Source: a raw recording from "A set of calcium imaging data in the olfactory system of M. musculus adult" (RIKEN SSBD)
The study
The authors use in vivo two-photon GCaMP imaging of sensory neurons, their axon terminals in glomeruli, and mitral/tufted cells, comparing activity during nasal airflow and during odors at several dilutions.

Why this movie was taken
It is one of many trials in a guaiacol/acetophenone series comparing periodic artificial sniffs with continuous airflow. Here the odor is acetophenone 1:100 with continuous airflow (both inferred from file labels; the odor itself may be pulsed). The signal is from mitral/tufted cells in the olfactory bulb, probably their dendrites in glomeruli (inferred); GCaMP variant not recorded. Both panels show the same 509 x 24 µm strip. Top: fluorescence in gray, fixed contrast, lightly smoothed. Bottom: dF/F against the mean of 47-52 s, 4 µm blur: black no change, red +30%, yellow +80%, white +150% or more, blue -25%, cyan -50%. Frames are 0.106 s apart, each the mean of 3 scans, covering 47.0 to 68.8 s of a 76 s recording. Stimulus times are not recorded; onset near 54 s is only inferred from other sampled trials. Detector offset is not subtracted, and motion and bleaching are not corrected. The trial was not chosen for what it shows.

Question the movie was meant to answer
Does fluorescence along the strip change around the time of odor delivery under continuous airflow, and if so where, when and in which direction?

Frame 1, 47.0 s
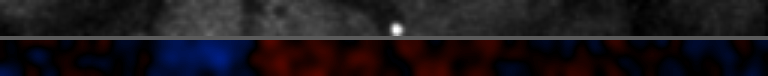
The strip most likely crosses several glomeruli of the mouse olfactory bulb, with GCaMP reporting calcium in mitral and tufted cells, probably in their apical dendritic tufts. Each glomerulus collects axons from sensory neurons sharing one odorant receptor. Those axons release glutamate onto the tufts, while periglomerular and short-axon cells inhibit or reshape the response, so an odor can raise calcium in one glomerulus and lower it in its neighbour. Sensory neurons in mice also respond to airflow pressure, so nasal flow can itself drive or pattern the bulb. This trial asks what acetophenone does when flow is continuous and the usual sniff rhythm is missing.

At 47.0 s, before the inferred odor onset, the tufts appear to be at a fluctuating resting level. Two patches of neuropil, about 55 and 80 µm wide and so glomerulus-sized, are separated by a dimmer gap. The narrower one sits only about 7% below its own 47–52 s mean (about 11% at its deepest), while the wider one is about 6% and the tissue beyond about 3% above theirs. This weak split suggests that neighbouring glomeruli carry separate ongoing activity, though one frame cannot exclude slight tissue movement. The compact bright body, about 9 µm across, could be a GCaMP-filled soma or an autofluorescent cell; it shows no distinct change.

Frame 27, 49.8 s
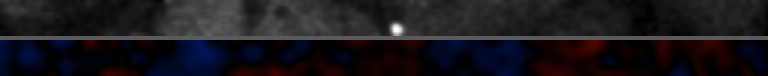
The mitral and tufted cell tufts remain at rest, with no sustained change in calcium before the inferred odor onset. The split at 47.0 s was momentary: the narrower glomerulus-sized patch was back at its mean within about 0.1 s, then swung as a whole, most clearly from about 12% below its mean at 49.2 s to 12% above at 49.5 s. Meanwhile the tissue beyond the bright body rose briefly near 47.4 s and dipped near 48.4 s, and the wider patch dipped by up to 10% near 48.9 s. These weak changes come and go without a fixed order, so none counts as a response.

Still, some swings fill one patch while its neighbours stay near baseline, which fits weak, independent background input to each glomerulus better than pixel noise alone. The compact body and patch borders hold their positions, making large sideways movement unlikely, but small focus shifts remain possible. No shared rhythm or steady airflow-driven rise is evident.

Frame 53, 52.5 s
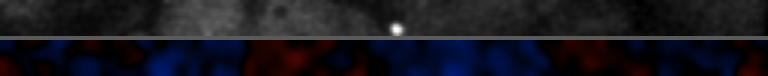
The mitral and tufted cell tufts are still at rest, with background activity organised by glomerulus. The narrower glomerulus-sized patch fell about 14% below its mean at 50.7 s, recovered by 51.1 s, rose about equally far, by 16%, at 51.7 s and dipped about 8% at 52.1 s. Each larger swing filled the patch and stopped at its borders, which suggests shared input to one glomerulus's tufts.

The wider neighbour was about 5% away from baseline in the opposite direction at 50.7, 51.6 and 52.1 s, but at 50.0 s both patches were raised by about 10% together. Across the whole resting period their signals are essentially uncorrelated, so separate inputs explain them better than fixed mutual inhibition.

Tissue beyond the bright body is slightly low around 52.1–52.5 s, within earlier flicker. Continuous flow is producing no sustained rise and no clear repeating rhythm here. That matters because regular artificial sniffs modulate these same glomeruli by roughly 10–15% before any odor, so the sensory neurons can follow flow, but this flow offers them little to follow.

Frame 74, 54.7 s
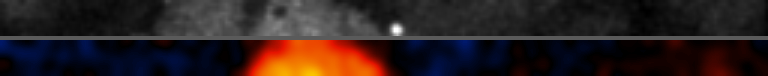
The mitral and tufted cell tufts in the wider glomerulus-sized patch have begun a strong calcium response, probably to acetophenone. After staying within about 10% of baseline, the patch reached about 45% above its mean by 54.7 s, and 60% or more in its core. A slight elevation of about 8–10% at 54.3–54.4 s had already returned to baseline by 54.6 s, so it was background flicker, and the true rise took no more than about 0.1 s to become obvious.

The increase fills the patch and stops near its domed border, while the bright body stays in place, so movement is an unlikely cause. This is what shared glutamate input from one receptor's sensory axons should produce, probably amplified by external tufted cells. A flow transient remains possible without stimulus times.

The narrower neighbour rose briefly at 52.9 s and then stayed mostly 10–18% below its mean from 53.6 to 54.3 s. It was back near baseline by 54.4 s, about 0.3 s before its neighbour surged, so its recovery was not tied to that surge. Tissue beyond the bright body shows only brief, weak swings, so the response so far is confined to one patch.

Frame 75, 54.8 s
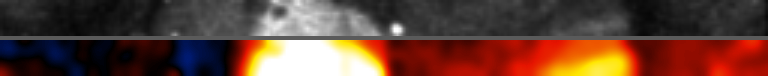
The odor response has spread from one glomerulus to a second within about 0.1 s. Calcium in the wider patch's tufts has climbed from 50–80% to at least 150% above baseline, and the tissue beyond the bright body, near baseline at 54.7 s, has risen too. There, a patch about 65 µm wide reaches roughly 60–90%, with an abrupt far border that suggests a glomerulus edge. Its later start probably reflects receptors with lower acetophenone affinity, or weaker or slower local excitation.

The tissue between these patches and at the far end rose about 20–35%, perhaps from weakly driven glomeruli, lateral dendrites or out-of-focus light. Scatter from the wider patch alone is unlikely, because the narrower neighbour touching it stays near or slightly below baseline. That dip is within earlier flicker, so it is not evidence of inhibition. The bright body has held its place, which argues against sideways movement. Such selectivity favours odor over a uniform flow effect.

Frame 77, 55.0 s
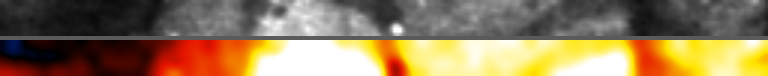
Acetophenone has now recruited tufts along most of the strip, with glomeruli joining in sequence rather than together. By 54.9 s the second patch had reached about 120%, with more than 150% in its core, and the broad neuropil between it and the bright body jumped from 20–35% to roughly 70–90%, then to about 110–140% by 55.0 s. The far end rose to about 85–125%. Such large, textured increases correct my suggestion that these areas were only weakly driven or lit by scatter; they probably contain other responsive glomeruli.

The narrower patch held near baseline until 54.9 s, then rose about 25–50% throughout by 55.0 s. Its neighbour was already strongly active, so scattered light cannot easily explain the delay. A later input phase, weaker receptor drive or transient inhibition could.

The wider patch looks little brighter than at 54.8 s, suggesting its fast rise is largely over. Tissue outside the narrower patch stays within about 6% of baseline although it can respond strongly to another odor, guaiacol, so the response is selective for receptor type. The bright body's surroundings rise only about 20–30%, which light from the adjacent neuropil could explain, so autofluorescence remains plausible.

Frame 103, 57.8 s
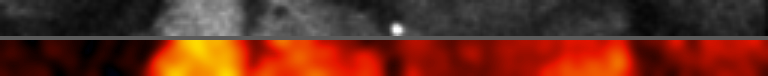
The odor response has become a train of waves, each glomerulus keeping its own place in a cycle of about 0.6 s. After the first peak near 55.0 s, calcium in the second patch peaked again at about 55.6, 56.3, 56.9 and 57.5 s at about 110–125%, with troughs near 35–40%. The broad neuropil beyond the bright body followed each peak by a few hundredths of a second, falling to about 20–25% between them, and the far end came slightly later still.

The wider patch kept the lead, peaking about 0.1 s before the second patch, but its peaks shrank from about 150% to 145, 130, 110 and 95%, and its troughs deepened from about 115% at 55.4 s to 8% at 57.7 s. Adaptation of its sensory input or growing local inhibition could each explain this. The narrower patch joined every cycle too, at about 80–90%, but peaked roughly 0.25 s after the second patch and so nearly opposite to its neighbour. Its slow start at onset therefore fits late phase rather than weak drive.

Bleaching or one shared focus shift would not give each glomerulus a different phase. With no such rhythm before odor under continuous flow, the even spacing most likely comes from odor delivered in pulses, though respiration was not recorded. Tissue outside the narrower patch changes by less than 10%.

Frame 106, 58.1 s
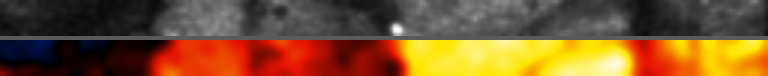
Acetophenone-driven activity has swept the strip again, in nearly the same order as at onset. The wider patch's tufts peaked first, reaching about 65% on average and 85% in places at 57.9 s as the second patch climbed steeply to over 100% by 58.0 s. The broad neuropil beyond the bright body jumped from about 30% to 75% and then 95% by 58.1 s, and the far end reached about 60–80%. This repeat suggests that each glomerulus has its own response latency, set by receptor affinity, sensory input timing or local excitation.

The narrower patch was already falling at 57.9 s, to about 30–45%, and reached about 26% at 58.0 s, so its peak belongs to the late phase of the previous cycle. The wider patch then fell to about 20–25% within 0.2 s, perhaps from brief input curtailed by inhibition. A small spot at the narrower patch's edge brightens as the wave arrives. It could be a responding cell or dendrite, since it is inconspicuous before the odor.

The peaks in the second patch and broad neuropil come about 0.6 s after their last, so the cycle has kept its pace.

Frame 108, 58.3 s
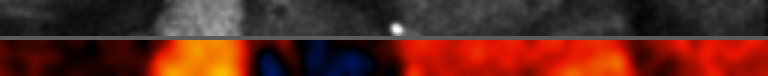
The glomeruli are now shutting off in roughly the order they switched on, while the narrower patch's tufts become active again. The wider patch, first to peak in this cycle, fell from about 25% to near or slightly below baseline, a dip no larger than earlier flicker. The broad neuropil beyond the bright body dropped from about 95% to 27%, and the second patch and far end fell with it, so their input probably came as a short burst, perhaps ended by presynaptic or periglomerular inhibition.

The narrower patch rose throughout from about 38% to 58% by 58.2 s, then levelled off, which strengthens the idea that it is a late-phase glomerulus. Late sensory input or rebound from its neighbours' inhibition would both fit. The bright body and a dark, cell-sized gap in the wider patch hold position, arguing against sideways movement. The falls are fast, more than half in 0.2 s, but they differ in timing between neighbouring glomeruli, so calcium clearance after brief input explains them better than a shared focus shift.

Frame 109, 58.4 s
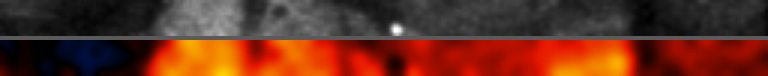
The wider glomerulus-sized patch has begun another cycle, again ahead of most of the strip. Within about 0.1 s its tufts went from slightly below baseline to roughly 40–50% near the narrower patch and less toward the bright body. The second patch also rose, from about 38% to 49%, while the broad neuropil between it and the bright body, and the far end, were still falling, to about 15–25%. Wider patch, then second patch, with the rest lagging, repeats the order at onset.

The wider patch last peaked about 0.5 s ago and is still climbing, which fits the steady cycle of about 0.6 s, or 1.67 Hz. That equals the period of the artificial sniffs used elsewhere in this series, so odor pulses at that pace are a better explanation than residual breathing. In other recordings mitral and tufted cells follow odor pulsed at 2 Hz and faster [PMC9145232].

The narrower patch holds at about 55% as its neighbour rises, so it is not strictly opposed to it. The bright body is unchanged.

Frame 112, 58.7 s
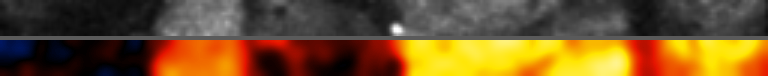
Another wave of mitral and tufted cell activity has crossed the strip in the same order. Tufts in the wider patch peaked at only about 45% at 58.5 s as the second patch climbed to about 85%, then to 107% at 58.6 s. The broad neuropil beyond the bright body went from about 22% to 98% by 58.6 s, and the far end reached about 70% by 58.7 s, when the wider patch was down to about 10%. The narrower patch dipped to about 28% and is recovering last.

Matching stages recur about 0.6 s apart, which favors regularly pulsed odor reaching sensory neurons whose receptors respond with different delays. The wider patch's peaks have shrunk since onset while later glomeruli remain strong, probably through adaptation or inhibition specific to that glomerulus.

The small spot at the narrower patch's edge brightens during its dip, as in the last cycle. Because it comes with the odor waves, it may be a juxtaglomerular cell or dendrite driven in phase with the other glomeruli. Guaiacol reverses part of the sequence in this same tissue, so the order reflects odor and receptor rather than position or a focus shift.

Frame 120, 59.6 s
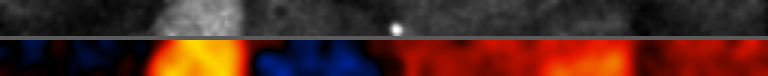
Mitral and tufted cells have carried another odor-driven wave, but tufts in the wider patch are dropping out of it. That patch's peaks have shrunk from above 150% near onset to only about 15–20% at 59.1–59.2 s. It still rose just ahead of the second patch, the broad neuropil beyond the bright body reached about 100% at 59.3 s, and the far end lagged before all three fell by 59.5 s. This peak came about 0.6 s after the last, keeping the 1.67 Hz pace.

Between its small peaks the wider patch now falls below baseline, by about 5% at 58.9 s and 11% at 59.5 s. I treated one such dip as flicker; its deepening at the same phase suggests reduced excitatory drive or inhibition between input bursts, with adaptation probably shrinking the peaks. The narrower patch reaches about 65–70% during the latest dip, in its usual late phase. The two patches show no such opposition at rest, so the pattern belongs to the odor response. Their phases differ and the bright body holds its place, which makes a common focus shift unlikely.

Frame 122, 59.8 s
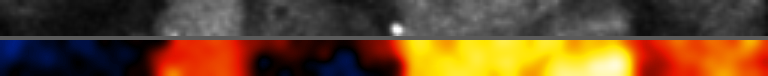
The mitral and tufted cells have started another odor-driven wave, but the wider patch's tufts, which led the early waves, now barely take part. Calcium there only returns from about 10% below baseline to near it. Meanwhile the second patch climbs from roughly 40% to 72% at 59.7 s and 100% at 59.8 s. The broad neuropil beyond the bright body lags, jumping from about 35% to 83% in the last 0.1 s, and the far end reaches only about 48%.

The second patch can therefore lead a wave without a preceding peak in the wider patch, so that patch probably does not trigger the sequence. Each glomerulus more likely has its own latency to shared rhythmic input. The wider patch's silence points to local adaptation or inhibition, since the others still respond strongly.

The narrower patch falls from about 65% to 37% as its edge spot brightens again. The spot keeps time with the odor waves, so a responding cell or dendrite is more likely than a rhythmic focus shift.

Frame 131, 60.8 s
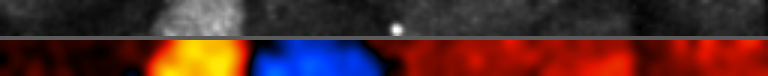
Acetophenone now appears to be suppressing the wider patch's tufts, while the other glomeruli keep following the rhythm. The second patch and broad neuropil finish one wave at 59.8–59.9 s, fall to about 25–30% by 60.1 s, then peak again at 60.4–60.5 s near 95–105%. The second patch leads again and the far end lags, and the 0.6 s interval keeps the 1.67 Hz pace.

The wider patch recovers only to near baseline at 60.3 s and sinks to about 22% below it by 60.8 s, nearly 30% in its core and deeper than its earlier dips. Loss of the added odor drive alone would return calcium toward rest, so ongoing activity is probably being reduced as well. Periglomerular or short-axon inhibition could do this, but so could a fall in resting excitatory input: in other work, suppressed calcium in these tufts nearly always came with a drop in glutamate release onto them [PMC8059884]. Bleaching fits poorly, since its neighbours still reach full peaks.

The narrower patch falls to about 25% as the others peak, then reaches about 70% in their trough. The dark gap in the wider patch fades because the tufts around it dim; the bright body and patch borders stay put.

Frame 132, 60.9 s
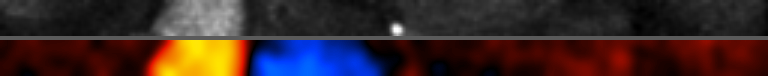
The mitral and tufted cells are at their quietest point between waves since the odor response began. Calcium in the broad neuropil beyond the bright body falls within 0.1 s from about 20% to only 4% above baseline. The second patch and far end drop to about 10–12%. Earlier troughs in the neuropil stayed near 20%, and the second patch, which starts each wave before the neuropil, never fell below about 30% and should already be climbing past 50% by this stage of the cycle. Its next rise has failed to start on time. The excitation that carried over between waves is therefore draining away, most simply because the next burst of odor input did not arrive, although one missed rise cannot yet show that the response is over.

The wider patch's tufts remain about 20–30% below baseline, consistent with suppression lasting through this trough. The narrower patch holds near 70%, so the fall elsewhere is not bleaching or a general loss of light. The bright body is steady.

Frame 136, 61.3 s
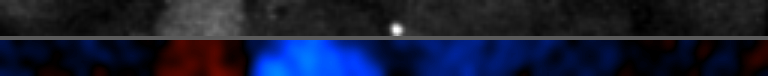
The odor response of the mitral and tufted cells appears to be ending, because the next wave has not come. By 61.3 s it is 0.8–0.9 s since the last peak, against the usual 0.6 s, yet the second patch and far end have only settled to around baseline. The broad neuropil beyond the bright body has slipped to about 10% below it. Odor-driven input from the sensory neurons has probably stopped; ten evenly spaced waves over about 6 s look like a finished train of odor pulses rather than a pause in breathing.

The narrower patch's tufts hold near 70% until 61.0 s, then fall to about 8% by 61.3 s, their lowest since joining the response. Here they fall without the other glomeruli rising, so opposition from neighbouring peaks is not needed; loss of a late excitatory input, followed by calcium clearance, would suffice.

The wider patch remains about 27% below baseline, suggesting that inhibition or reduced resting drive outlasts the excitation. The bright body is steady, making general light loss unlikely.

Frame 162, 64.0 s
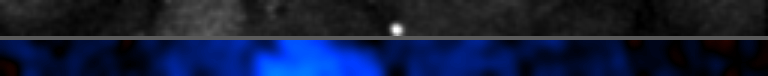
Acetophenone-driven waves have stopped, but reduced calcium now outlasts them in two neighbouring glomeruli. No wave appears in 2.7 s, or more than four usual cycles: the second patch and far end stay within about 8% of baseline, and the broad neuropil sits only about 5% low. Odor-driven sensory input has probably ended.

The narrower patch's tufts kept falling past rest, from about 8% above baseline to near zero at 61.6–61.7 s and more than 20% below by 62.4 s. They then wavered between 15 and 23% below before rising to about 11% below by 64.0 s. This dip outlasts the brief pre-odor ones, suggesting a post-response undershoot, perhaps from after-hyperpolarization, lingering inhibition or less resting input.

The wider patch stays about 26–29% below throughout, with hardly any fluctuation, so its suppression follows a separate, slower course and seems to quench its background activity. The dark gap and bright body are steady, making a focus shift unlikely. Brief weak rises outside the narrower patch remain within flicker.

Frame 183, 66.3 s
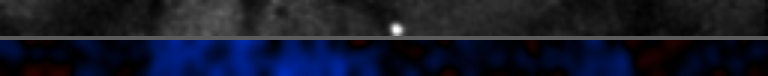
The wider patch's mitral and tufted cell tufts are slowly coming out of suppression. Their calcium is still about 24% below baseline at 64.4 s, then recovers in small steps to about 17% below by 65.1–65.8 s and 9% below by 66.3 s. Bleaching could not reverse like this. The suppression has also lasted more than 5 s, well past the last wave, which suggests a slow process such as lingering inhibition, after-hyperpolarization or reduced resting input; the movie cannot separate these.

The narrower patch instead swings as a unit: at baseline at 64.5 s, about 23% below at 64.8 s, at baseline again at 65.1 s and about 23% below at 65.6 s. The swings are as large as its pre-odor ones but ride on a mean about 14% lower, so background activity has returned on top of a remaining undershoot. Its neighbour does not mirror them, which argues against fixed opposition or a shared focus shift.

The other glomeruli stay near rest; a rise of about 5% at the far end at 65.5 s fades, and no wave returns.

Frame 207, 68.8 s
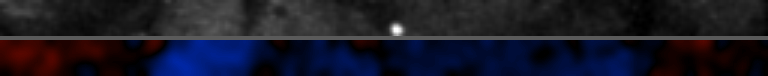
The wider patch's mitral and tufted cell tufts have largely recovered from suppression. They come within about 2% of baseline at 66.5 s, relapse to 10–13% below until 67.2 s, and from 67.5 s stay within about 5% of it. Their suppression therefore outlasted the last wave's peak by roughly 7 s, fitting slowly fading inhibition or resting input that gradually returned. The return of small swings also suggests that background activity is back.

The narrower patch again changes as a unit: about 25% below baseline at 66.6 s, slightly above at 67.1 s, then mostly 5–17% below. Its mean is still about 11% low while the swings are as large as before odor, so resumed background activity and a lingering undershoot probably coexist. Tissue outside it rises only about 4% during the dips at 66.7 and 68.8 s, within flicker.

No wave returns elsewhere. Across this trial, acetophenone evoked staggered excitation in most glomeruli at a pace of 1.67 Hz, probably set by odor pulses, and prolonged suppression in one, despite continuous flow.

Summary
Sensory axons sharing one odorant receptor excite mitral and tufted cell tufts within a glomerulus, while local interneurons inhibit and reshape the activity. From 47.0 to 54.6 s, the tufts showed only weak flicker, sometimes filling one glomerulus-sized patch and largely uncorrelated between neighbours. Calcium surged in the wider patch by 54.7 s, then in the second patch and broad neuropil, and in the narrower patch by 55.0 s. Activity then came as ten evenly spaced waves, 0.60 s apart (1.67 Hz). In each early wave the wider patch led the second patch by about 0.1 s, the broad neuropil followed it by about 0.04 s and the far end by about 0.08 s, and the narrower patch came about 0.24 s later, nearly opposite to the wider one. The wider patch's peaks shrank steadily from above 150% to baseline by 60.3 s, and it settled about 27% below. The last wave peaked at 60.4–60.5 s. The narrower patch stayed active until 61.0 s, then fell to about 20% below rest and resumed fluctuating around a lowered mean. The wider patch regained baseline around 67.5 s. Odor pulses, turned into glomerulus-specific latency, adaptation and suppression, probably explain this.

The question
Yes: fluorescence changes strongly near the inferred odor onset, in both directions. Rises begin in the wider patch at 54.7 s and cover most of the strip by 55.0 s, while tissue outside the narrower patch stays within about 10% of baseline. The 58.4 s frame shows unequal activity between glomeruli. At 60.9 s the narrower patch is about 70% above baseline and its neighbour 20–30% below. By 68.8 s only weak changes remain, compared with flicker at 47.0 s.

A second trial with the same label repeats the pattern, and guaiacol produces a different one in the same tissue: the outside tissue responds strongly, the narrower patch weakly, and the wider patch slowly without going below baseline during the odor. The response is therefore odor-specific, and a shared focus shift is unlikely. Before odor, continuous flow shows almost none of the 10–15% rhythm that artificial sniffs impose. Stimulus times and an odor-free trial are still missing.

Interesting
1. Waves repeat under nominally continuous flow at exactly the artificial sniff period, with a conserved order. Pulsed odor most likely paces them, because the rhythm is absent before and after odor and equally regular across trials; residual breathing is less likely. Receptor affinity or local excitation could set latency, and guaiacol partly reverses the order. I am confident of the rhythm, fairly confident of its source. Record valve timing, respiration and nasal pressure, and image sensory axon terminals alongside the tufts.

2. The wider patch switches from the first strong response to suppression outlasting the last wave's peak by about 7 s, and does so in both acetophenone trials under continuous flow. This could mean lingering inhibition, after-hyperpolarization or reduced resting input. Other work found suppressed tuft calcium nearly always paired with reduced glutamate [PMC8059884], so inhibition should not be assumed. I am confident of the switch, unsure of its mechanism. Repeat across dilutions, image glutamate on the tufts and block GABA receptors locally.

3. The narrower patch peaks in the others' troughs, and its activity outlasts the last wave by about 0.5 s. In sniff trials, clean airflow moves it nearly in step with its neighbours, so acetophenone appears to shift its phase rather than reveal fixed opposition. Delayed input or release from inhibition could explain this. My confidence in the phase is high, in the cause low. Silence short-axon cells and compare its sensory terminals with its tufts.

